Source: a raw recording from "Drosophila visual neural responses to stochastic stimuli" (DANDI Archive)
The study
The authors image neurons of the motion-detection circuit in the optic lobe of living Drosophila during visual stimulation, and alter ion channel expression in single cell types to ask how the timing of excitatory and inhibitory inputs sets the speed tuning of motion detection.

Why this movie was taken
It is one of many recordings collected to measure the response dynamics of individual cell types. This is a control female with no manipulation listed; other flies in the set have RNAi against the calcium channel cacophony in CT1. The single grey panel shows two-photon fluorescence (930 nm excitation) of GCaMP6f in lobula terminals of the inhibitory amacrine cell CT1; brighter means higher calcium. The clip covers 0 to 59.69 s in 195 frames, each averaging 4 raw frames (about 0.31 s, using the stated 13 Hz), so faster changes are blurred. It is an excerpt (raw frames 363-1142 of 11577), not chosen for its content. Stimulus identity and times are not stored. Stripes or uniform flicker are probably stray stimulus light. Frames appear already motion-corrected, which can leave black margins and jumps; bleaching is uncorrected. Contrast is fixed; scale and orientation are unknown.

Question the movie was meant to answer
How, if at all, does calcium in CT1 lobula terminals change over time during visual stimulation in a control fly?

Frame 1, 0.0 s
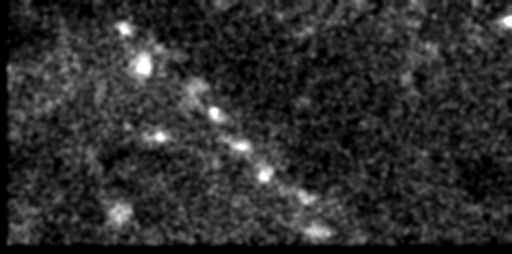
CT1 is a single giant amacrine cell in each optic lobe that sends one small terminal into every visual column, in medulla layer M10 and in the first lobula layer. Earlier work indicates that thin neurites isolate these terminals electrically, so each behaves almost as its own local neuron. In the lobula, CT1 is driven mainly by OFF-pathway inputs such as Tm9 and Tm1. Its terminals are GABAergic and contact T5 dendrites, supplying the inhibition that, offset in space and time from excitation, helps T5 prefer one direction and speed of motion. Depolarization should open voltage-gated calcium channels, including cacophony, so GCaMP6f reports a signal close to transmitter release. This control fly shows those dynamics with cacophony intact.

Here, about half a dozen compact varicosities form an oblique row with dim gaps between them, as expected for neighbouring columnar terminals in one lobula layer. A few others lie off the row, and I cannot assign them to columns or to CT1 with certainty. The terminals differ in brightness, but calcium, indicator amount and focal depth all contribute, so one frame cannot separate active from resting terminals. This is only a starting level; whether terminals change together or independently must come from later frames.

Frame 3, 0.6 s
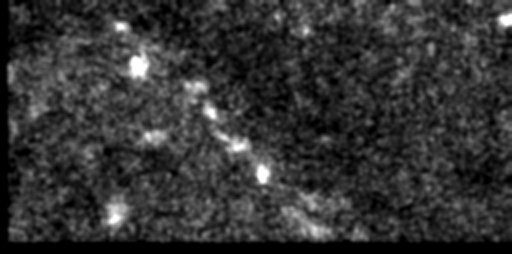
The fly's view probably brightens here. Between 0.3 and 0.6 s an even extra signal appears across the whole field, raising the darkest tissue as much as the neuropil, so it is stray stimulus light rather than calcium and marks a probable ON step. In other work CT1 lobula terminals raise calcium to OFF bars and lower it to ON bars at the same place [PMC8371135], so these terminals might now lose calcium.

Above the local background, the row averages only about 6% less than before, and its members differ. The second-lowest terminal loses about half its signal and spreads, and the isolated varicosity beside the row loses its bright core. One terminal lower in the row and the off-row varicosity farthest below it look slightly brighter. A fall within 0.6 s is fast enough to be GCaMP6f reporting calcium clearance, but the tissue also shifts slightly and the varicosities change shape. A small change in focal depth plus photon noise explains these differences equally well.

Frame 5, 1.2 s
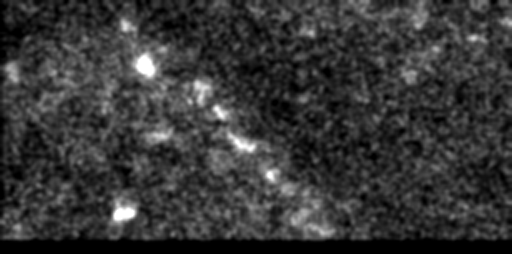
The stray stimulus light stays on, and the row of CT1 terminals now averages about 15% less net signal than before it came on. That is the direction expected if brightening withdraws OFF drive from their columns. The loss is uneven, though. The three lowest terminals account for most of it, while the large upper terminal keeps its bright core and its nearest neighbours and the middle terminal hold or gain slightly. Electrically isolated columns could differ this way if the bright stimulus did not cover them all.

The terminal lower in the row, which had looked brighter at 0.6 s, is now smaller and dimmer, while the off-row varicosity farthest below it first fades slightly and then becomes compact and bright by 1.2 s. The sharpest changes coincide with the largest sideways shift of the tissue so far, after 0.9 s, when several varicosities also change outline. Brain movement bringing different parts of each terminal into focus therefore remains a strong alternative to a calcium decrease.

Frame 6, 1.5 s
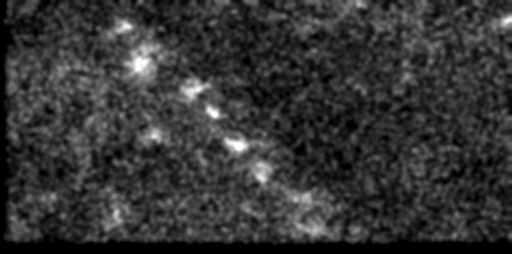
The CT1 terminals in the row still show no common rise or fall in this step, with the stimulus light unchanged. The large upper terminal loses its compact bright core and becomes more diffuse, while the row terminal just below it looks slightly fuller and the middle ones stay bright. A change of drive shared by all these columns should have moved these neighbours the same way.

The largest change is in the off-row varicosity farthest below, which goes from one of the brightest structures at 1.2 s to a faint streak about 0.3 s later, losing more than half its signal. If this is calcium, it was a brief local transient followed by fast clearance. GCaMP6f usually decays over a few hundred milliseconds, so such a drop is possible but quick. The tissue shifts sideways again at this moment and several varicosities change outline, so this varicosity probably slipped in and out of focus. Its peak at 1.2 s is therefore not good evidence of a response.

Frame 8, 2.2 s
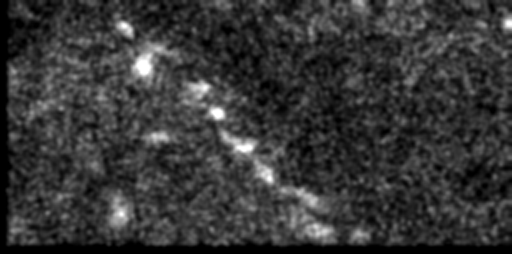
The upper CT1 terminals dim together at 1.8 s and recover by 2.2 s, although the stimulus light stays level throughout. The uppermost varicosity, the large upper terminal and the two below it each lose roughly a fifth to a third of their signal, while the middle terminal and the one below it hold. By 2.2 s the upper terminals have regained much of their loss, and the large upper and small mid-row terminals are compact and intense. A brief loss of OFF drive to neighbouring columns could do this, and GCaMP6f could report it, but no field-wide change in light accompanies it, so only a local change in the stimulus would explain it.

The lower terminals also sharpen and elongate until they nearly join, perhaps showing thin neurite or terminal edges newly in focus. With the tissue shifting again, blur at 1.8 s followed by better focus probably explains much of this. The off-row varicosity farthest below reappears in place, supporting the earlier view that it had slipped out of focus.

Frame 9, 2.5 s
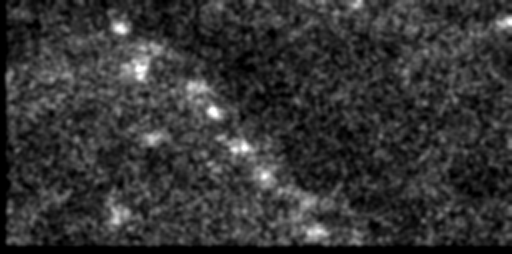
The CT1 terminals do not sustain the possible shared rise at 2.2 s. The large upper terminal loses its intense core and becomes patchy, and the off-row varicosity farthest below fades. The small mid-row terminal stays compact and nearly as bright, while the uppermost varicosity and the lowest bright one in the row hold their signal or look slightly more compact. A brief common depolarization followed by calcium clearance should have let all these neighbours decay together. Electrically isolated terminals could differ this way, and 0.3 s is enough for GCaMP6f to fall partway.

However, the tissue shifts sideways again, and the lower terminals that had nearly joined separate into blurrier spots, so their thin connecting edges probably left focus. This weakens the dip-and-rebound reading and favours movement, with photon noise adding to the patchiness. The small mid-row terminal, bright in both frames, is the better one to follow for a real change.

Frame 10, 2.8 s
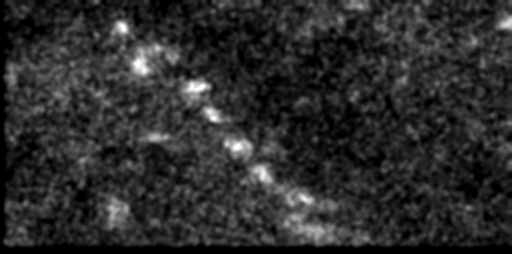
The stimulus light goes off, and most CT1 terminals brighten in the first full frame without it. The even extra signal that had lain over the field for about 2 s falls back to its starting level by 2.8 s. OFF steps depolarize CT1 in other work [PMC8371135], which should open calcium channels in these terminals, and GCaMP6f can report a rise this fast. The row gains about 14% above its local background and is back near its level before the light. The terminal just below the large upper one gains most, about 50%, becoming a compact bright bar. The large upper, middle, next-lower and second-lowest terminals rise as well.

Not all take part. The uppermost and small mid-row terminals barely change, and the lowest loses its bright core and spreads. CT1's electrical isolation would allow that. Changing outlines still argue for caution: the isolated varicosity beside the row flattens into a thin streak, so the tissue probably moved. This is nevertheless the best-timed candidate for a visual response so far.

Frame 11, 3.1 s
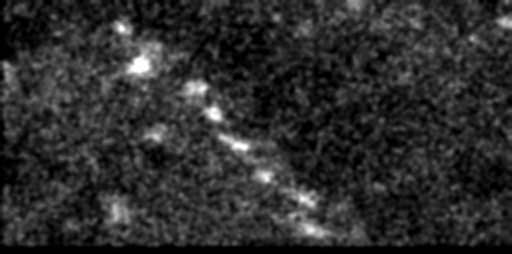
Net signal along the row reaches its highest level so far about 0.4 s after the stimulus light went off, as a brief OFF response in CT1 would predict. The large upper terminal gains about a fifth, its core larger and more intense, and the small mid-row, second-lowest and lowest terminals also rise. The terminal just below the large upper one loses its compact bar and looks diffuse, but it keeps about nine-tenths of its signal, so its gain is spread rather than gone. The middle terminal and the one below it fall somewhat. OFF input arriving at different times or strengths in isolated columns could give this mixture.

The row was about 11% lower during the light than just before it and has now recovered fully, so the whole sequence runs in the expected direction. But the middle terminal stretches into a thin streak and the isolated varicosity becomes rounder again, which calcium alone would not do. Movement during the light and better focus after it could produce the same dip and recovery.

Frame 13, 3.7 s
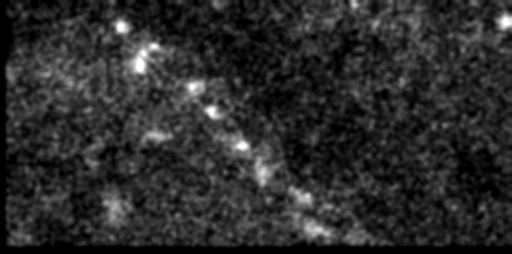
Most CT1 terminals come down together from the peak that followed the end of the light. Over 0.6 s the row loses about 12% of its net signal: the large upper terminal, the one just below it, the small mid-row terminal and the second-lowest all weaken. Calcium clearing after a brief OFF-driven depolarization would fit, and GCaMP6f follows decay on this scale. Two terminals differ: the one below the middle brightens at 3.4 s and is diffuse again by 3.7 s, while the uppermost varicosity becomes compact and brighter.

Shape still limits this reading. By 3.7 s the large upper terminal is a narrow spot with two smaller spots leading off one side, and simple clearance should dim it in place without revealing new bright parts. A different slice through a lobed terminal or its neurite is probably in focus. A weak response to the end of the light is therefore possible, but a single light period with the tissue moving cannot establish it.

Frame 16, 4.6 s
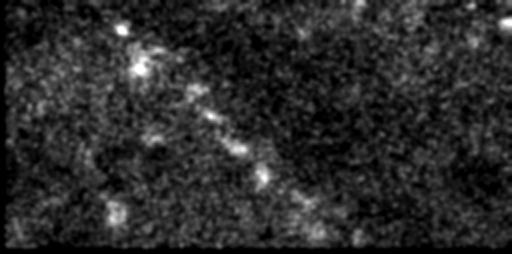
The CT1 terminals still show no shared calcium rise or fall, but the two ends of the row drift apart. The two lowest row terminals fade into diffuse patches by 4.3 s and have not recovered at 4.6 s, whereas the uppermost varicosity stays compact and bright throughout. Calcium slowly falling in a few columns as their OFF drive weakens would fit, and so would a slight tilt of the tissue carrying that end out of focus; their loss of outline favours the tilt.

The large upper terminal dims and spreads, then regains a bright core at 4.6 s without its neighbours: the terminal just below it becomes patchy and the small mid-row one thins. A local calcium rise is possible, but this swing is like its earlier ones. The distant terminal at the field's edge weakens and blurs at 4.3 s, then is intense at 4.6 s. It is cut by the border, so movement alone could change how much of it is seen. The uppermost varicosity is now the best reference.

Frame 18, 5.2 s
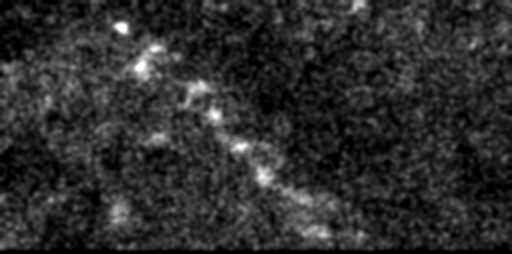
The CT1 terminals still show no shared calcium rise, and the slow decline suspected at the low end of the row does not continue. The two lowest row terminals regain some outline by 4.9 s, the lowest as a short bright bar that is slightly weaker at 5.2 s. Returning OFF drive could raise calcium in those columns, but recovery of shape along with brightness better fits the tissue tilting back into focus.

The large upper terminal keeps its bright core at 4.9 s, then resolves by 5.2 s into two bright parts joined by a thin bridge, while its lower neighbour shows a hooked process. These are probably lobes and neurites of the terminals entering the focal plane, as suspected at 3.7 s. The off-row varicosity farthest below fades over both steps, a possible local calcium fall, though it has come and gone before. The uppermost varicosity dims and stretches at 4.9 s before becoming compact again, so it is not the steady reference I proposed.

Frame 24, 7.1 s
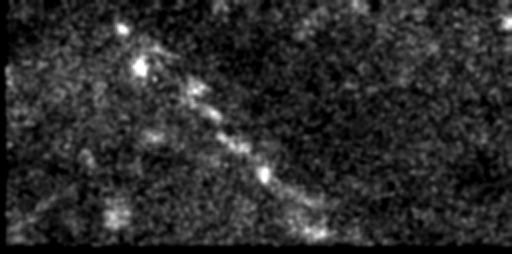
The CT1 terminals still show no calcium rise shared along the row, but several now go through a slower swing that reverses within about 2 s. The large upper terminal loses its bright core by 5.5 s, stays a dim arch until about 6.5 s, then regains a compact, intense core by 7.1 s. The second-lowest terminal does the opposite, sharpening to a peak near 6.2 s and fading again by 7.1 s. OFF drive reaching different columns at different times could produce opposite changes in isolated terminals.

However, the arrangement at 7.1 s resembles that at 5.2 s, and a thin neurite-like strand and a bright spot at the field's edge appear as the tissue shifts. The tissue therefore probably moved out of one focal plane and back. The upper terminal's thin side process persists from 5.5 s onward, supporting the earlier view that it is a real lobe or neurite. The off-row varicosity's return weakens the local calcium fall suggested at 5.2 s.

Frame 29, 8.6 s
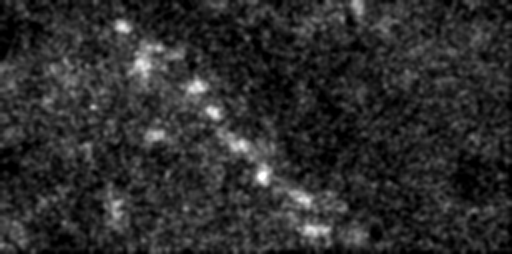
The CT1 terminals repeat the slow opposite swing seen between 5.2 and 7.1 s. The large upper terminal loses its intense core by 7.4 s and stays mostly dimmer and arched, with a partial rebound at 8.3 s, while the second-lowest terminal goes from a faint smear to a distinct bar by 8.6 s. OFF drive falling in one column and rising in another could do this. But the same pairing of dim arch and sharpened bar has returned, and the neurite-like strand fades out by about 8.0 s, so the tissue has more likely tilted back to its earlier focal plane.

The four terminals from the middle down do brighten together by roughly a third at 7.7 s. Shared OFF drive is possible, but no change in stray light marks it, and most of the gain in the terminal below the middle is gone one frame later. The middle terminal stays compact and bright until 8.3 s, then is diffuse again. The off-row varicosity farthest below thins gradually, probably through focus, though a slow local calcium decline is not excluded. The small mid-row terminal remains compact, arguing against strong drive there.

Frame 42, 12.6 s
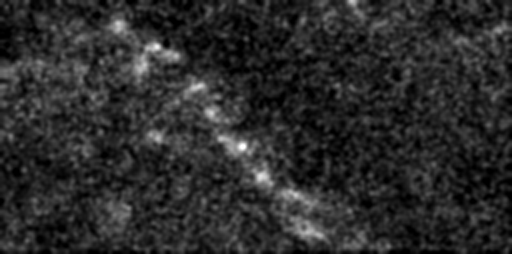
The upper CT1 terminals dim sharply at 9.5 s and recover within one frame. The uppermost varicosity, the large upper terminal and the one below it fall to about half to two-thirds of their usual signal, while the lower terminals largely hold. OFF drive withdrawn from a few neighbouring columns could do this, but so complete a fall and recovery in 0.3 s is fast for GCaMP6f. The terminals lose outline as they fade, so one end of the row probably tilted out of focus.

The slow opposite swing does not return: apart from that dip the large upper terminal stays a lobed arch, without regaining its single intense core. That weakens any idea of a rhythmic drive with a period of about 2 s. The small mid-row terminal peaks near 10.5 s, drops by about half at 12.0 s, rebounds fully at 12.3 s and is low again at 12.6 s, which shows how large its ordinary flicker is. The uppermost varicosity peaks near 10.2 s and fades abruptly at 11.4 s as neighbours blur. The off-row varicosity is diffuse by 9.2 s and remains so; a lasting calcium fall or loss of focus could explain that.

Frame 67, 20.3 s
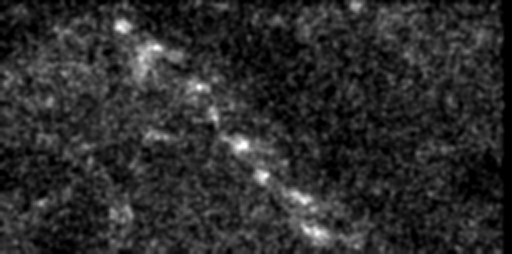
The row of CT1 terminals holds its calcium signal slightly below its earlier level, by roughly 8% compared with 3.7 to 7.1 s, without any abrupt shared rise or fall. The loss is uneven. The large upper terminal brightens briefly at 13.2 to 13.5 s, then settles as a dim arch, and the terminal below the middle one weakens, while the uppermost varicosity and the second-lowest terminal are not reduced. Falling OFF drive or bleaching should lower more of them alike, so slow drift in depth is the likelier cause. A widening motion-correction margin shows the tissue drifting over the same seconds.

The small mid-row terminal is compact and bright at 13.8 s, weakens to a blurred spot by 17.8 s, sharpens at 19.1 s and is a thin streak at 20.3 s. Its upper neighbour follows part of this. Changing OFF drive to adjacent columns is possible, but both lose outline as they dim, while the lowest terminal is compact at 17.8 s. The uppermost varicosity is strongest near 19 s, perhaps a local calcium increase or better focus. The isolated varicosity beside the row fades by 16.6 s and recovers only as a faint streak.

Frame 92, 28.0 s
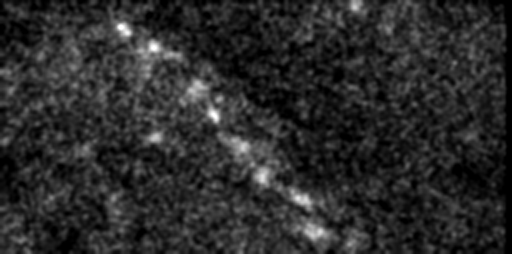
Six of the eight CT1 terminals dim together around 26.8 to 27.1 s, and the row is back by 27.4 s. Withdrawn OFF drive could lower calcium in all of them, and half a second suits GCaMP6f better than the single-frame dips. But the terminals soften as they fade, and no change in stray light accompanies it, so defocus is at least as likely. The second-lowest terminal keeps its signal.

Two neighbours also change over several seconds. The middle terminal loses about a fifth of its signal near 21.8 s and stays lower, although its core is still compact at 22.8 s. The small mid-row terminal is weak and unsteady until about 24.6 s, then averages about a third more from 25 s onward. The two changes come some 3 s apart, so they do not look like OFF drive passing directly from one column to the next, though isolated terminals could change separately. The isolated varicosity beside the row is compact at 22.8, 25.5 and 28.0 s, so its earlier fade was not a lasting calcium loss. The motion-correction margin varies meanwhile, and drift could contribute to both trends.

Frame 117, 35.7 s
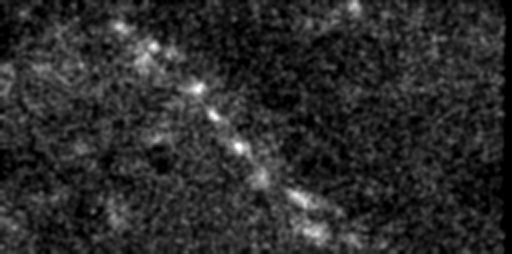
The uppermost varicosity holds a higher signal for about 5 s, while the rest of the CT1 row stays near its usual level. From about 30.5 to 35 s it averages some 15% more than in the preceding seconds, with brief lapses, before weakening at 35.7 s. Stronger OFF drive to that one column could raise its calcium, with electrical isolation sparing the large upper terminal beside it. Slow drift that centres this small varicosity in focus would look the same. The middle terminal is compact again in several views and the small mid-row terminal remains distinct, so neither shows a lasting fall.

Near 33.2 and 33.8 s the row average dips by about a tenth. At 33.2 s the large upper terminal becomes a faint branched outline, and the uppermost and small mid-row terminals dim, but the middle and second-lowest keep their signal. Shared loss of OFF drive should not spare them, so blurring of part of the row is likelier. The large upper terminal passes from a hook to a bar and then small separate spots, most simply different slices through its lobes.

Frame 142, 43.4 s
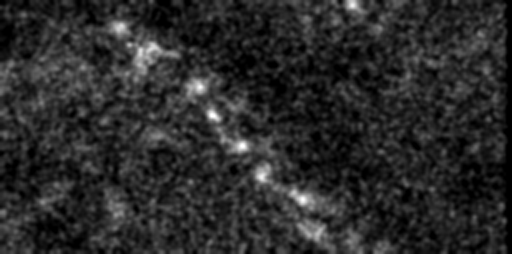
The uppermost varicosity loses its raised signal and stays low for most of this interval, while the other CT1 terminals keep theirs. It becomes a faint smear by 37.2 s, recovers partly from 37.8 to 38.8 s, then sits about a third below its 30.5 to 35 s level from 39.4 to 43.1 s. OFF drive weakening in that column alone could lower its calcium for seconds, and isolated terminals would permit it. The varicosity also softens as it fades, so slow drift carrying that end of the row out of focus is about as likely.

Much of the row dims briefly at 37.2, 39.4 and 43.1 s and returns each time within one frame. At 39.4 s the terminal just below the large upper one is diffuse yet keeps its total signal, while the two lowest lose a fifth to a third, which favours defocus over a shared calcium fall. The terminal below the middle one is stronger from about 40 s but falls again at 43.1 s, so it shows only flicker. The large upper terminal repeatedly shows the same forked outline, supporting real lobes or a neurite.

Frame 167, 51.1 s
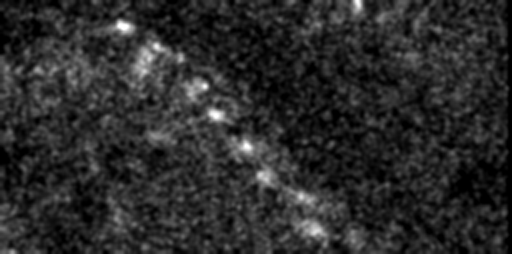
The CT1 terminals dim together at 44.9 s more deeply than at any earlier moment, and recover in the next frame. The row falls by about a quarter, every terminal is below its average, and outlines blur even in the middle one. Withdrawal of OFF drive from all these columns would produce a shared dip, but a loss and near-complete recovery in 0.3 s each is fast for GCaMP6f, and stray light does not change. A brief movement out of focus is likelier.

The uppermost varicosity regains its signal from 45.8 s and, with ordinary flicker, averages from 48 to 51 s what it had between 30.5 and 35 s. Stronger OFF drive to that column could raise calcium locally, with isolation sparing the large upper terminal, which stays a dim fork; slow drift in focus is about as likely. Around 49.2 to 49.5 s several other terminals are also sharp and bright and the row briefly stands about 15% above its average, which suits good focus or a weak shared rise. The terminal below the middle one is compact at 47.4 s but diffuse again at 48.6 s, so it shows no sustained rise.

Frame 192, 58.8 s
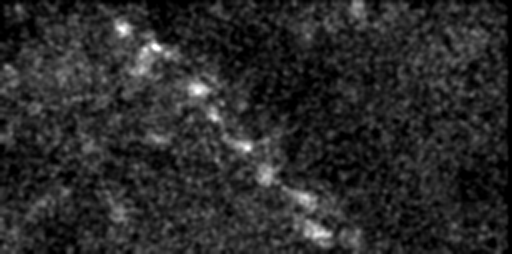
Most CT1 terminals dim together at 56.3 s, less deeply than at 44.9 s, and recover by the next frame, so calcium along the row ends near its recent level. Five of the eight terminals are clearly weak, the two losing most being the one below the middle and the lowest. The middle terminal spreads but keeps nearly all its signal, and the one just below the large upper terminal is not reduced at all. Withdrawal of OFF drive from most columns could do this, but terminals that blur without losing total signal point to a brief movement out of focus.

The uppermost varicosity stays bright to about 55 s, fades to roughly half by 57.2 s and is compact again at 58.8 s, so its higher signal was not continuous. The terminal just below the large upper one ends compact and bright while the small mid-row terminal thins and its link to the middle one reappears, a familiar focal-plane arrangement. These seconds thus show a fluctuating baseline without a clear visual response; weak or faster ones could be hidden.

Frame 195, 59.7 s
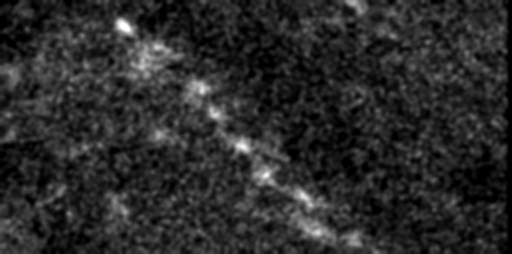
The CT1 terminals end the excerpt without a calcium rise or fall shared along the row. The uppermost varicosity softens to a faint smear by 59.4 s, then is compact and very bright at 59.7 s. GCaMP6f could report a local rise this fast, but with no later frame its persistence or decay cannot be tested, and the middle terminal and the off-row varicosity farthest below also blur at 59.4 s and sharpen again, so refocusing probably contributes.

The large upper terminal's forked core and side process dissolve into a diffuse patch, but its total signal is unchanged, so this is a change in depth rather than a calcium fall. The terminal just below it loses its bright core by 59.4 s and only partly recovers. Over the minute the row has lost roughly a tenth of its signal compared with the first 10 s, nearly all of it by about 20 s. The loss is concentrated in the large upper terminal and a few others and absent from the uppermost one, so slow drift in depth explains it better than bleaching or a falling calcium level.

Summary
CT1 is a single inhibitory amacrine cell with a small terminal in each visual column. Its lobula terminals receive mainly Tm9 and some Tm1 input [PMC6338461]; they respond positively to OFF bars and negatively to ON bars at the same place [PMC8371135]. Calcium entry should then support GABA release onto T5, shaping its direction and speed tuning. Thin neurites are thought to let each terminal act almost alone.

Here, a row of eight terminals kept a GCaMP6f signal from 0 to 59.7 s. One stimulus event is visible: even stray light raised the whole field from about 0.7 to 2.7 s, probably a 2 s brightening of the screen. Net of that light, the row averaged about 11% less during it than just before, returned to its earlier level in the following 0.9 s, peaking at 3.1 s, and then declined. Later, individual terminals fluctuated, and much of the row dimmed briefly at 9.5, 26.8 to 27.1, 44.9 (deepest) and 56.3 s, usually with blurred outlines. The uppermost varicosity was bright from 30.5 to 35 s, about a third lower from 39.4 to 43.1 s, and bright again by 48 s while the others stayed level. The row lost roughly a tenth of its signal by about 20 s, mostly in a few terminals. Focus changes probably caused much of this, though local calcium changes remain possible.

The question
The movie answers the question only partly. The best candidate for a visual response is the dip during the stray light and the recovery after it, because it has the ON-decrease, OFF-increase direction known for CT1 and is larger than the same comparison made at any other time in the clip. It is weak, however. It happens once, the second-lowest and lowest terminals contribute much of it, and the tissue jumped sideways most during those same seconds. The later row-wide dips have no matching change in stray light. Apart from the light period, stimulus times are unknown, and with 0.31 s averaging, weak or fast responses could be hidden. In another recording of this set, with cacophony knocked down, CT1 terminals rose and fell together by tens of percent over several seconds; nothing that strong or sustained occurs here. The clip therefore suggests, but cannot establish, a small response, and cannot give its timing.

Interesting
1. Calcium along the row may fall when the light comes on and rebound when it goes off. If real, CT1 would be signalling brightness increases by releasing less GABA, which would disinhibit T5. Confidence is low. Averaging many light steps aligned to stimulus times, with a calcium-insensitive red marker to remove movement, would test this.

2. The uppermost varicosity changes over several seconds without its neighbours. That could be local drive in an electrically isolated column, or slow drift in focus at one end of the row. Confidence is high that its signal changed, low that it reflects calcium. A red marker and small flashes confined to one column would decide.

3. Thin links join some neighbouring terminals, as between the low ones at 59.7 s, and the large upper terminal looks lobed. The links may be the neurites thought to isolate columns, and the lobes could be subcompartments or two overlapping terminals. Confidence is moderate for real structure, low for function. A high-resolution stack matched to electron microscopy, then single-column stimulation, would show whether calcium spreads.

